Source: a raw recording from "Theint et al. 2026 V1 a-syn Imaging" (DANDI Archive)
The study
Lewy body dementias involve alpha-synuclein aggregates in cortical neurons and impaired visual perception. Thy1-jRGECO1a mice were injected in primary visual cortex (V1) with alpha-synuclein pre-formed fibrils, which seed aggregates, or a control solution, then imaged awake through a cranial window over months.

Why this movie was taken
One of many recordings of spontaneous and visually evoked activity. Mouse 595, awake and head-fixed, 3 months after injection; the file does not say which injection. Two-photon imaging, upper layers of V1. jRGECO1a, a red calcium indicator, brightens in firing neurons and their processes; it does not report aggregates. Left: fluorescence. Right: rise above each pixel's 30th percentile, 0% black to +60% white, smoothed; faint flickering grain is photon noise. By protocol, gratings in one of 8 directions were shown to the opposite eye for 1 s, then 3 s gray; onsets and directions are not in the file. Excerpt of 59.6 s, 150 frames, 0.4 s each (four 10 Hz frames averaged, so fast events blur). Pixels 1.1 µm. Aligned rigidly; motion in depth and bleaching uncorrected. Not chosen for content; may be uneventful.

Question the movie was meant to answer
What activity, if any, do V1 neurons and their processes show while gratings are presented, and where and when?

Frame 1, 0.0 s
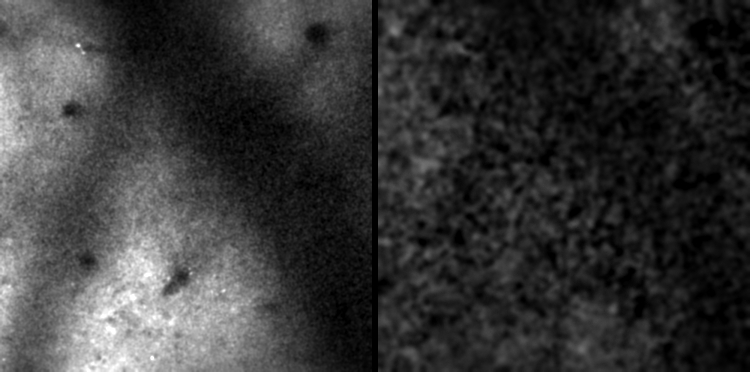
The tissue is upper-layer V1 of an awake mouse, where excitatory neurons expressing jRGECO1a under Thy1 send dendrites and axons into a dense felt of neuropil. When a neuron fires, voltage-gated channels admit calcium, which binds the indicator and brightens it within tens of milliseconds; in Thy1-jRGECO1a lines the signal then falls by half in only about 0.11-0.18 s [PMC6181368], so a short burst can fade within one or two of these 0.4 s frames. In mouse V1, a grating typically drives only the neurons tuned to its orientation or direction, and locomotion and arousal scale those responses. The experiment asks whether such activity appears here three months after injection, but this file cannot tell us whether the cortex carries seeded aggregates.

Most of the fluorescence is diffuse, as expected of neuropil, and few cell bodies stand out. The plane could lie in layer 1, or at the top of layer 2, where silent neurons are hard to tell from neuropil because the indicator is dim at rest and kept out of the nucleus. The broad dark bands are probably shadows of pial vessels absorbing light above the plane, and the compact dark holes are probably vessels descending through it. The small bright puncta could be indicator held in lysosomes, a known habit of jRGECO1a [PMC4846379], or fine processes.

At this moment the neuropil is moderately raised, roughly 10% above its low level on both sides of the main vessel shadow, and no soma or dendrite is clearly active.

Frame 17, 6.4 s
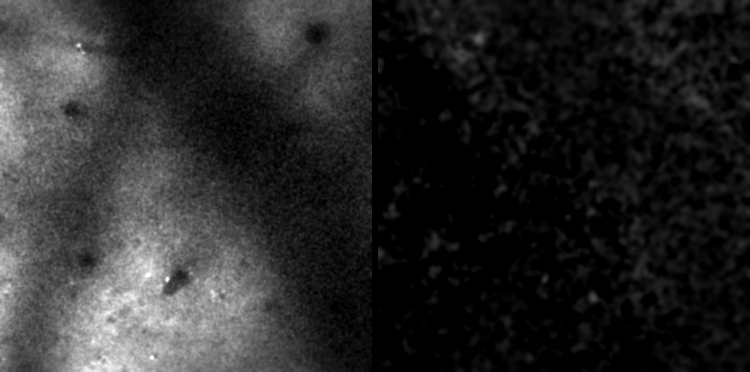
Individual neurons fired as the neuropil went through a shared rise in calcium and then quieted. After a brief jump at 2.4 s, diffuse signal built up from about 3.2 s, stood 10-17% above its low level between 4.4 and 5.6 s on both sides of the main vessel shadow, and had fallen back by 6.4 s. The likely source is many dendrites and axons firing loosely together, summed because single processes are not resolved.

Three compact sites then brightened out of step with that diffuse signal. One in the tissue near the shadow's edge rose by about 25% at 5.6-6.0 s. A second, right at the edge, and a third beyond the central descending vessel rose by about 30% at 6.0 s, still glowing at 6.4 s while the neuropil fell. Rapid onset and fading in place fit calcium entering and clearing from single cells; the edge site is about 10 µm across, so it is probably a soma or its top.

The bright puncta kept most of their contrast through the fall at 6.4 s, so the plane probably did not move far and much of the drop is a real loss of neuropil calcium. Two rises about 3 s apart could be visual drive, arousal or spontaneous activity.

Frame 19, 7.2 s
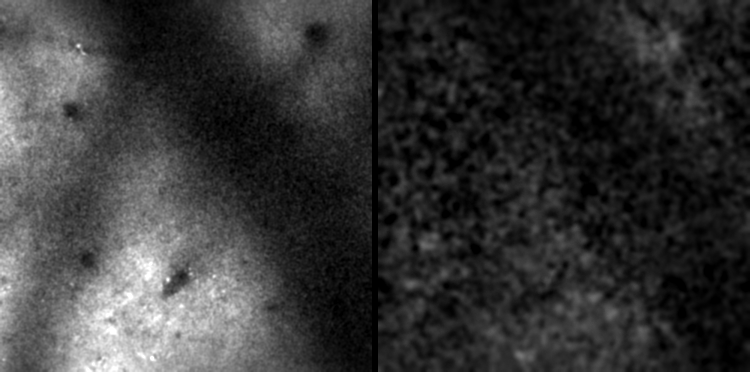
The neuropil's calcium signal came back within about 0.4 s, and no soma or dendrite fired clearly. At 6.4 s the diffuse signal on the near side of the main vessel shadow had sunk to its low level; by 6.8-7.2 s it was about 5-11% higher again, and the tissue beyond the shadow rose in parallel. A dip and rebound this quick is within the reach of jRGECO1a, whose signal halves in a fraction of a second, and the bright puncta held their contrast through it. A real pause and return of loosely shared firing in axons and dendrites is therefore more likely than a shift in depth.

The three sites that fired around 6.0 s had returned to the level of their surroundings or close to it by 7.2 s, the pattern of a short burst ending. Weak compact spots at 6.8 s had mostly faded by 7.2 s and are poor evidence for active processes. By 7.2 s the neuropil beyond the shadow, near the other descending vessel, was slightly brighter in a patch, which could be locally denser dendritic or axonal calcium.

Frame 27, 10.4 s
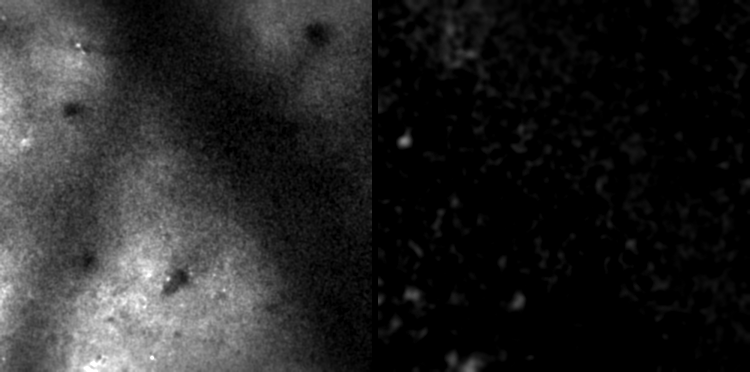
The neuropil settled slowly, then its signal fell abruptly while a few small structures brightened against the trend. The diffuse calcium signal on the near side of the vessel shadow ebbed from 7.2 to 9.2 s and was still modest at 10.0 s, consistent with loosely synchronous firing dying away. Between 10.0 and 10.4 s it dropped by about 7% to below its usual low level, and the tissue beyond the shadow fell too. The bright puncta did not lose contrast in that step, so a quick end to shared firing explains it better than a shift in depth.

A compact spot near the tissue's edge was already about 15% above its surroundings at 10.0 s and reached about 34% at 10.4 s, just as the neuropil fell. A weaker spot brightened below the central descending vessel, and a cluster farther along the edge was active in both frames. Because they rose while the diffuse signal sank, they are probably single neurons or thick dendrites firing independently; a gradual fade in place would support that.

The similar dip at 6.4 s came 4.0 s earlier, matching the grating cycle, so visually paced neuropil activity is possible, though two events could coincide by chance.

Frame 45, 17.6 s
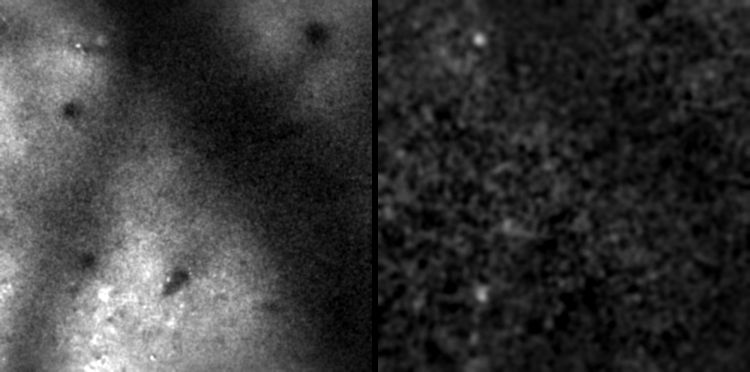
Individual neurons went on firing briefly while the neuropil passed through a weak rise, a shallow trough and a broader rise at 17.6 s. The edge spot of 10.4 s faded in place, from about 34% above its surroundings to 18% at 10.8 s and almost nothing by 11.2 s, as calcium clearing from a cell would. Another cell-sized spot nearer the tissue's corner flashed at 12.0 s and again at 16.0 s, each time for only a frame or two.

Diffuse signal recovered by 11.6 s, was slightly stronger at 12.8 s, and was low from 14.4 to 15.2 s. It built again from 16.4 s and by 17.6 s stood about 6-10% above its low level on both sides of the main vessel shadow, probably from many axons and dendrites firing loosely together, as visual drive or arousal could produce.

At 17.6 s the site at the shadow's edge that fired at 6.0 s was bright again in the same place, so it is probably one neuron reactivated. A weaker spot rose in the bright tissue beside the central descending vessel. The shallow trough of 14.4-15.2 s roughly continues the 4.0 s spacing of the drops at 6.4 and 10.4 s.

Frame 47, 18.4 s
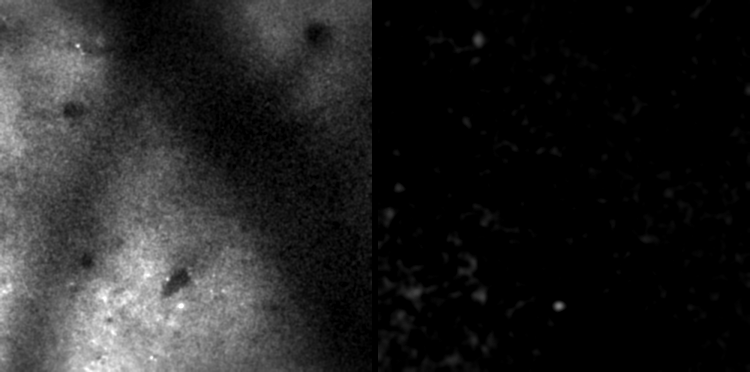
At least three neurons or processes were active while the neuropil's broad rise ended in another abrupt drop. The cell at the shadow's edge peaked at 18.0 s, about 38% above its surroundings, and had dimmed to about 25% by 18.4 s, a calcium transient clearing in place. The spot beside the central vessel also peaked near 18.0 s and was fading by 18.4 s. A smaller one, about 8 µm across and close to that vessel, was rising at 18.0 s and brighter still at 18.4 s, so it is probably a separate dendrite or soma top with its own timing.

Diffuse signal eased by 18.0 s, then by 18.4 s nearly all the tissue fell to 4-7% below its usual low level. The bright puncta kept their contrast, and the cells brightened or faded independently of the drop, so neither a shift in depth nor a loss of illumination explains it well. Loosely shared firing in axons and dendrites probably stopped together.

Drops at 6.4, 10.4 and 18.4 s, with a shallower trough around 14.4-15.2 s, fit the 4.0 s grating cycle, which suggests that the neuropil follows the stimulus, although onset times are missing.

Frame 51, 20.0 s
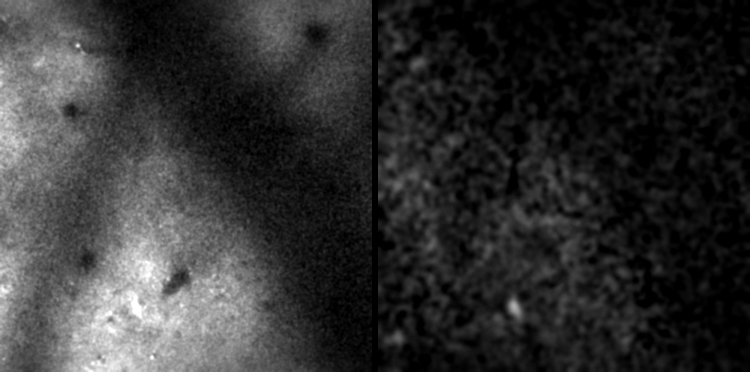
The neuropil's signal stayed low longer this time, then climbed back. It sank further, to 6-9% below its usual low level, at 18.8 s, began to recover at 19.2 s and by 20.0 s was about 8% above it on the near side of the vessel shadow, with little change yet beyond. That gradual, uneven return is probably loosely shared firing building up again in dendrites and axons.

The small spot close to the central descending vessel faded in place over about 1.2 s, from roughly 43% above its surroundings at 18.4 s to 36, 18 and then 7%, a gradual clearance that fits calcium after a burst. On the vessel's other side a different structure appeared at 19.6 s and was brighter at 20.0 s, standing out in the raw fluorescence too. It tapers at its ends and is about the size of a cell body, so it is probably a soma giving off a dendrite as it fires. A third spot near the tissue's edge came and went within about 0.8 s.

Puncta at the vessel's edge dimmed a little at 20.0 s, so slight local movement beside the vessel is possible.

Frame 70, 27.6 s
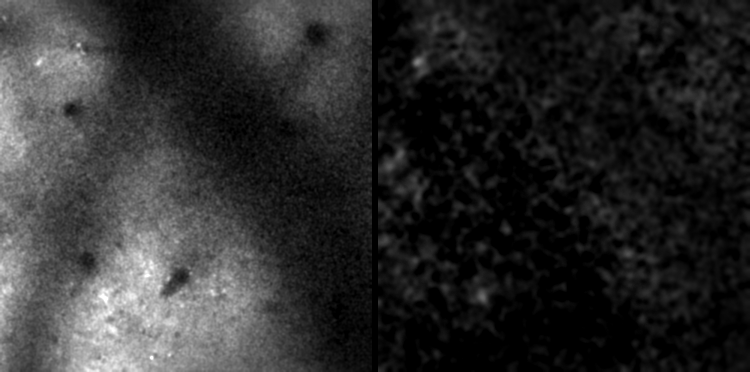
A succession of single neurons fired while the neuropil rose twice and fell unevenly. The tapering cell of 20.0 s was as bright at 20.4 s and had nearly faded by 20.8 s, as calcium clears. Diffuse signal then reached about 10-14% above its low level on both sides of the main vessel shadow near 20.8-21.6 s, was weak from 22.4 to 24.8 s, surged again at 25.6-26.0 s and by 26.8 s was 3-8% below its usual low on the near side.

Cell-sized spots fired near the tissue's edge at 22.0-22.4 s and, more strongly, at 26.0 s. Between two descending vessels another was bright at 25.2 s and weaker by 26.4 s; it was about 10 µm across with one bright side and a dimmer centre, which is how a soma looks when the indicator is kept out of its nucleus. At 25.6-26.0 s two sites that had fired together around 6.0 s, one near the shadow and one beyond the central vessel, fired together again, 20 s or five grating cycles later.

At 26.4 s tissue beyond the shadow was still raised while that around the central vessel was low, so the fall was not simultaneous everywhere. The fall around 26.4-26.8 s again fits the 4.0 s spacing from 18.4 s, and the low of 24.0 s was shallow.

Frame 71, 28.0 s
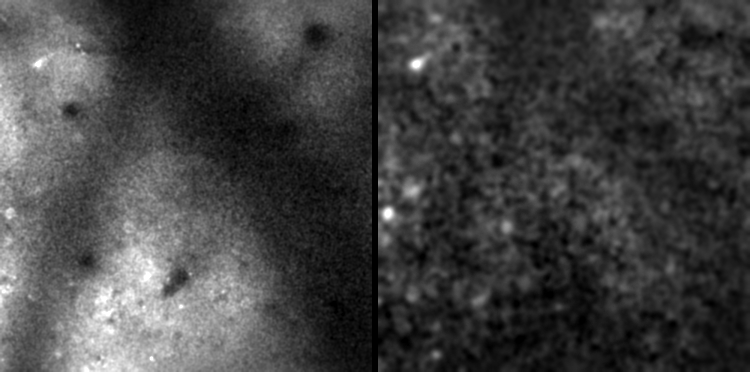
Several neurons fired together as the neuropil's signal rose across nearly all the tissue within 0.4 s. The teardrop-shaped structure near the tissue's edge had been about 18% above its surroundings since 27.2 s and reached about 33% now. Its body is roughly 10 µm across and continues into a short tail, clear in the raw fluorescence too, so it is probably a small soma or soma top giving off a dendrite. Farther along the same edge, a rounded, cell-sized structure with no clear counterpart at 27.6 s rose by about 40%. Weaker spots nearby, including the ring-shaped cell of 25.2 s, rose in the same frame.

Local firing on top of shared neuropil activity would produce this pattern. The near-side tissue climbed 8-15% above its low level, while the vessel shadow rose by about a quarter, much more in proportion. Some of the added light was therefore spread evenly rather than coming from bright tissue, perhaps stray screen light or scattered fluorescence from elsewhere.

Puncta beside the central vessel dimmed somewhat, so a small shift may contribute, but the bright structures stayed in place and differed in onset, which favours calcium. A fade at fixed shape would strengthen that.

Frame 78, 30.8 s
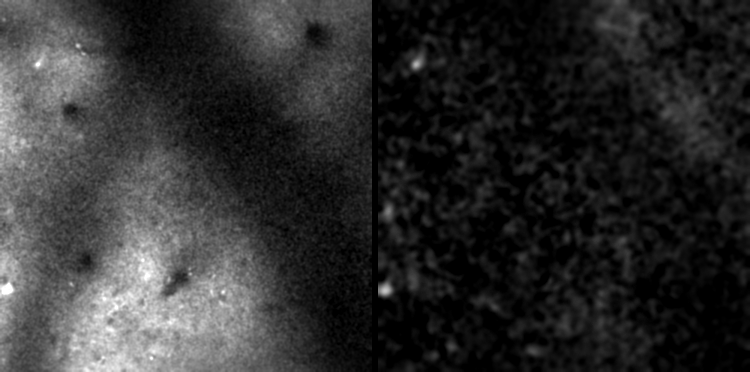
The same neurons kept firing for about 2.5 s while the neuropil's shared signal stayed high, and then most of it faded by 30.8 s. The teardrop cell was bright through 28.8 s, dipped at 29.2 s and stayed bright from 29.6 to 30.8 s. The rounded one was bright through 28.8 s, nearly gone by 29.6 s, brightest at 30.4 s and fading at 30.8 s. Repeated bursts in two cells, perhaps sharing input, would do this. At 30.4 s a larger pair lit up beyond the central descending vessel and was gone by 30.8 s, which jRGECO1a allows because its signal can halve in under 0.2 s in these mice [PMC6181368]. A further cell at the tissue's edge brightened at 30.8 s.

The strong 29.6 s peak was nearly equal in absolute terms across the shadow and the tissue on either side, so stray light or scattered fluorescence probably supplied much of it. A pair of normally steady puncta also lost most of its contrast at 29.6-30.0 s, so the brain probably did move then. The teardrop cell remained bright during that moment, however, so its signal is not explained by the movement.

A mouse becoming aroused or moving could drive both the burst of firing and the shift.

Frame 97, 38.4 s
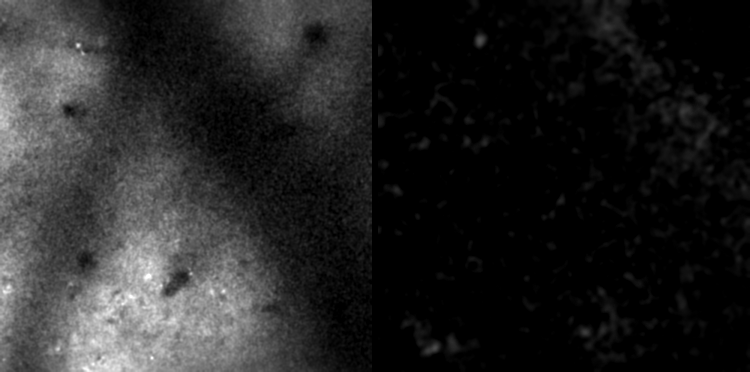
Neurons fired one after another while the neuropil alternated between raised and low states. Diffuse signal was moderately raised around 32.4-34.0 s and more broadly at 37.2-38.0 s, and fell below its usual low level on the near side at 34.4-34.8 s and 38.4 s. The bright puncta kept their contrast through these falls, so shared firing starting and stopping explains them better than the brain moving between two depths.

Near the tissue's edge, two neighbouring cells about 17 µm apart took turns: one at 32.0-32.8 s and again at 36.8-37.2 s, the other at 33.6-34.0 s, where a cell had also fired at 26.0 s. The change of position is therefore a change of active cell. At 35.6 s a spot rose in the tissue wedge beside the shadow and another near the central vessel. At 37.6-38.0 s the cell at the shadow's edge fired for a third time, with a neighbour that had fired with it around 6.0 s, exactly 32 s or eight grating cycles earlier.

Both lows fit the 4.0 s spacing from 18.4 s onward, strengthening a grating-cycle link. A zone beyond the vessel shadow stayed raised, and the shadow's far edge lay about 4 µm inward while its near edge held, so the vessel may have narrowed, although locally stronger neuropil would look similar.

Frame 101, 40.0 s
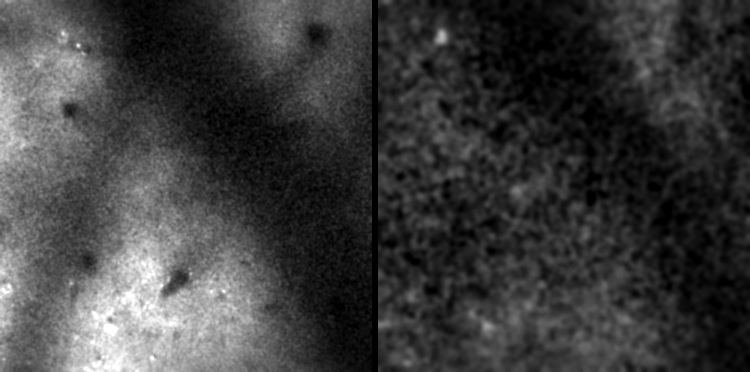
The neuropil stayed below its usual low level through 38.8 s and only began recovering at 39.2 s. Its signal then climbed until both sides of the main vessel shadow stood about 11-16% above that level at 40.0 s. Because the core of the shadow, where little tissue signal should make any added light most obvious, rose least, stray screen light is an unlikely cause of this climb. Many dendrites and axons firing loosely together probably produced it, since the bright puncta showed no sign of the plane moving far.

A weak patch in the tissue wedge beside the shadow, hinted at by 39.2 s, held its place and strengthened with the neuropil. It lies where a spot fired at 35.6 s, so it is probably the same cell or dendrite becoming active again. At 38.8 s one of the two neighbouring cells near the tissue's edge flashed for a single frame, again at the place where it fired at 36.8 s. At 40.0 s another structure near the edge brightened abruptly by about 30%, in the raw fluorescence too. It is about 10 µm across with a dimmer centre, so it is probably a soma with indicator excluded from its nucleus.

The slow recovery resembles that after 18.4 s, which would fit a repeating cycle.

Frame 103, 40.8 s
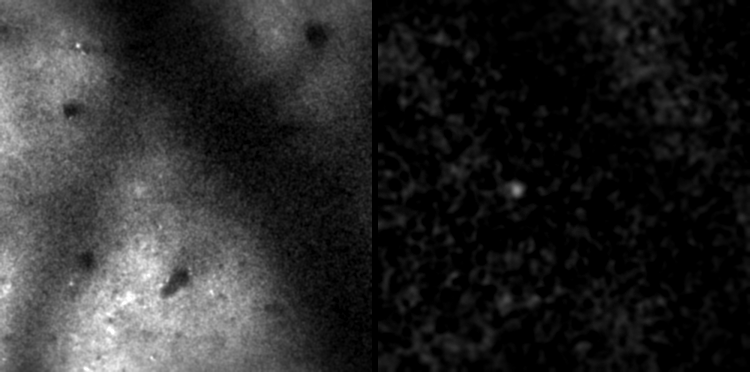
Two neurons had clear calcium transients while the shared neuropil signal ebbed. The weak patch in the tissue wedge beside the main vessel shadow sharpened by 40.4 s into a compact spot about 10 µm across and 31% above its surroundings, clear in the raw fluorescence too. At 40.8 s it was still about 28% above them in the same place. It had fired at that place at 35.6 s and around 36.8 s, so this is probably one cell, a soma or soma top, firing repeatedly.

The ring-shaped cell near the tissue's edge peaked at 40.4 s, about 39% above its surroundings, and had dropped to about 11% by 40.8 s. That rise and fall is as fast as jRGECO1a allows in these mice, where the signal can halve in under 0.2 s [PMC6181368], and its dimmer centre fits cytoplasm filled around a nucleus. Movement would not be expected to remove one cell while leaving the other unchanged.

The neuropil eased at 40.4 s and by 40.8 s was only slightly above its usual low level, the end of the 40.0 s rise and not a deep low. It therefore says little about the grating cycle.

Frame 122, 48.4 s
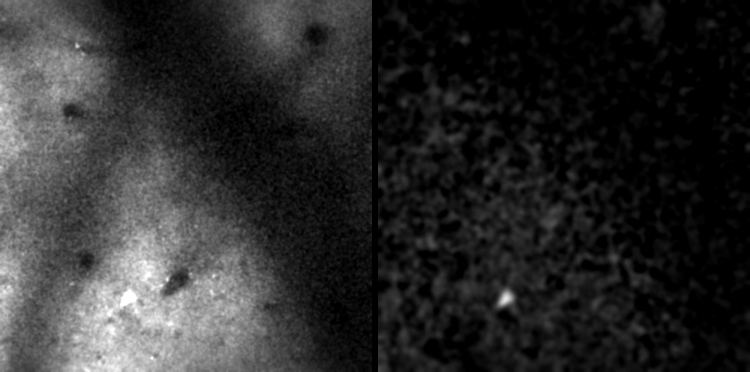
A neuron near the central descending vessel had the most striking transient of this interval. It lit up within 0.4 s at 47.6 s, stayed bright to 48.4 s, and stands out in raw fluorescence as a roughly triangular body about 14 µm wide, the size and shape of a pyramidal cell's soma. It was as bright as the display shows, so its true rise may be larger. The dark area beside it was there beforehand, so it does not signal movement.

Earlier, a spot near the bottom of the bright tissue rose by about 30% at 42.4-42.8 s, even as the neuropil around it sank, and a cell at the edge that had fired at 36.8 s fired again at 44.0 s. The wedge cell had dimmed almost to its surroundings by 41.2 s.

The neuropil signal fell to 5-10% below its usual low level at 42.8 s, recovered by 43.2-44.4 s, collapsed nearly everywhere at 44.8 s, and was raised again by 46.4 s and at 47.6 s, then mostly on the near side of the vessel shadow. The bright puncta were unchanged in both lows, so shared firing probably stopped twice. The 42.8 s low continues the 4.0 s spacing, while that at 44.8 s is an extra one.

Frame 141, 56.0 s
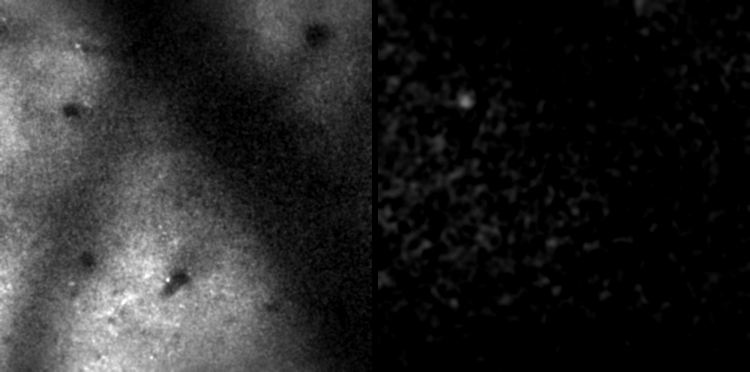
The pyramidal-looking cell near the central descending vessel dimmed in place and was gone by 49.2 s. It was still visible but fainter at 48.8 s, keeping its position as it shrank into the background, which fits calcium clearing after a short burst.

The neuropil quieted to 2-9% below its usual low level at 50.4-50.8 s, rose briefly at 51.2 s on the near side of the vessel shadow, dipped at 53.2 s, was raised on both sides at 53.6-54.0 s, and by 54.8-55.2 s was again low nearly everywhere. The bright puncta kept their contrast through these falls, so loosely shared firing in dendrites and axons starting and stopping is the likelier cause. The lows at 50.4-50.8 and 54.8-55.2 s are about 4 s apart and fit the earlier spacing, supporting a grating-cycle link.

Compact spots kept firing out of step with the neuropil. One at the tissue's edge was bright at 53.6 s, and at 54.4 s the ring-shaped cell of 25.2 s was active again, about 21% above its surroundings, just as the diffuse signal was falling. Another, bordering the upper descending vessel, appeared at 55.6 s and reached about 22% by 56.0 s while tissue around the central vessel stayed low, probably a cell or dendrite there beginning to fire.

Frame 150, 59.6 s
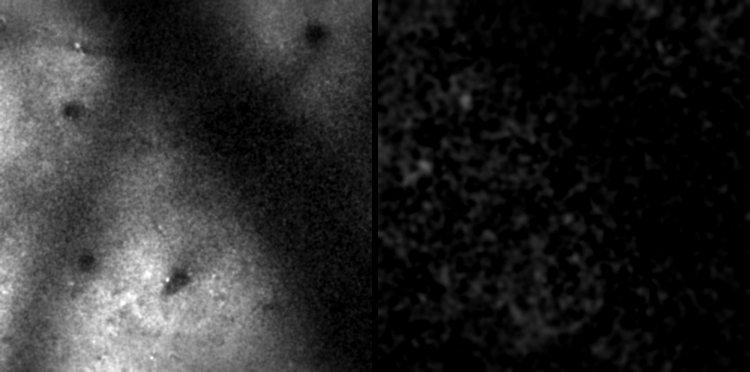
A cell or dendrite beside the upper descending vessel finished a brief burst, and the neuropil rose once more and fell before the movie ended. The spot dimmed in place, from about 22% above its surroundings at 56.0 s to 18, 12 and 3% by 57.2 s, a steady fade that fits calcium clearing better than a vessel rim shifting. It reappeared only weakly in the same place at 59.6 s, close to the noise, so a second firing is possible but not established. No other cell fired strongly.

Diffuse signal was low at 57.2-57.6 s, raised by about 5% at 58.4 s on the near side of the vessel shadow, low again at 59.2 s and modestly back at 59.6 s. The 58.4 s rise was absent from the shadow itself, which favours tissue signal over stray screen light, so loosely shared firing in dendrites and axons probably supplied it. The bright puncta did not dim with the 59.2 s fall.

The 59.2 s low roughly fits the 4.0 s spacing, while the low at 57.2-57.6 s falls between. Overall the lows keep returning near the grating cycle more often than not, which suggests a visually paced neuropil signal, but onset times are still needed to say which phase of the stimulus drives it.

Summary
In upper-layer V1, firing admits calcium into axons, dendrites and somata, and jRGECO1a brightens; unresolved processes sum into a diffuse neuropil signal. Here two kinds of activity appeared.

The neuropil waxed and waned throughout, by roughly 5-15%, with rises near 4.4-5.6, 17.6, 21.6, 25.6, 28-30, 37.6, 40.0, 47.6, 53.6-54.0 and 58.4 s and falls near 6.4, 10.4, 18.8, 26.8, 34.8, 38.4, 42.8, 44.8, 50.4 and 55.2 s. The bright puncta kept their contrast through the falls, so depth motion or changing illumination is unlikely to have caused most of them; 28-31 s is the exception, with evenly added light and a brief shift.

Single neurons also fired sparsely, mainly on the near side of the main vessel shadow. Over 40 compact brightenings rose by roughly 10-40% and faded in place within about 0.4-1.2 s, and no comparable local dimming occurred, as movement would have produced. Most were about 10 µm across, some with a dimmer centre or a tapering process, and one near the central descending vessel at 47.6-48.4 s was triangular and about 14 µm wide. These are probably somata, so the plane probably cut the top of layer 2. Firing was densest at 28.0-30.8 s and sparse after 56 s. A slow dimming of about 4-6% per minute in the tissue is probably bleaching.

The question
V1 neurons and neuropil were active, and the neuropil probably followed the gratings. A 4.0 s cycle explains about 23% of the variation in overall signal, against about 5% for typical other periods (p about 0.002); it averages a peak followed about 1.2 s later by a trough, some 7% lower. Two other grating movies, one from this mouse, show the same 4.0 s pacing, while this mouse's movie before a black screen shows none clearly. Neuropil in mouse V1 is known to respond reliably to gratings [PMC5519560]. The cycle's rise was not uniform over the field, so screen light alone does not explain it, though it may contribute.

The cells fired at about 25 sites, scattered from the shadow's edge to the tissue around the central descending vessel. Without onsets and directions, neither response latency nor tuning can be judged. Nothing here bears on alpha-synuclein.

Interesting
1. Several cells refired at gaps that were multiples of the 4.0 s cycle. The cell at the shadow's edge fired at 6.0, 18.0 and 38.0 s, and its neighbour at 5.6, 25.6 and 37.6 s. Across all repeating sites, half of 44 gaps fell within 0.4 s of a multiple, against 30% expected. Each cell may respond at one phase of the stimulus, perhaps to its preferred direction. Confidence is moderate for the pacing and low for tuning. Recorded onsets and directions would test it.

2. A pair of puncta near the tissue's edge was visible almost throughout, did not rise with the neuropil, and lost most of its contrast only at 29.6-30.0 s. They could hold indicator in lysosomes, as jRGECO1a does [PMC4846379], or be lipofuscin. I am confident they persist, but not of their identity. Spectral separation, indicator-free mice and LAMP1 staining would test this.

3. The burst at 28.0-30.8 s combined at least six active cells, extra light spread evenly even into the vessel shadow, and a brief loss of puncta contrast. The mouse may have moved or become aroused, raising firing, shifting the brain and letting in stray light. Confidence is low to moderate. Running, pupil and screen records would separate these. Afterwards, at 32-38 s, tissue beyond the shadow stayed raised and the shadow's far edge lay about 4 µm inward, so the pial vessel may have narrowed; a plasma label would show it.

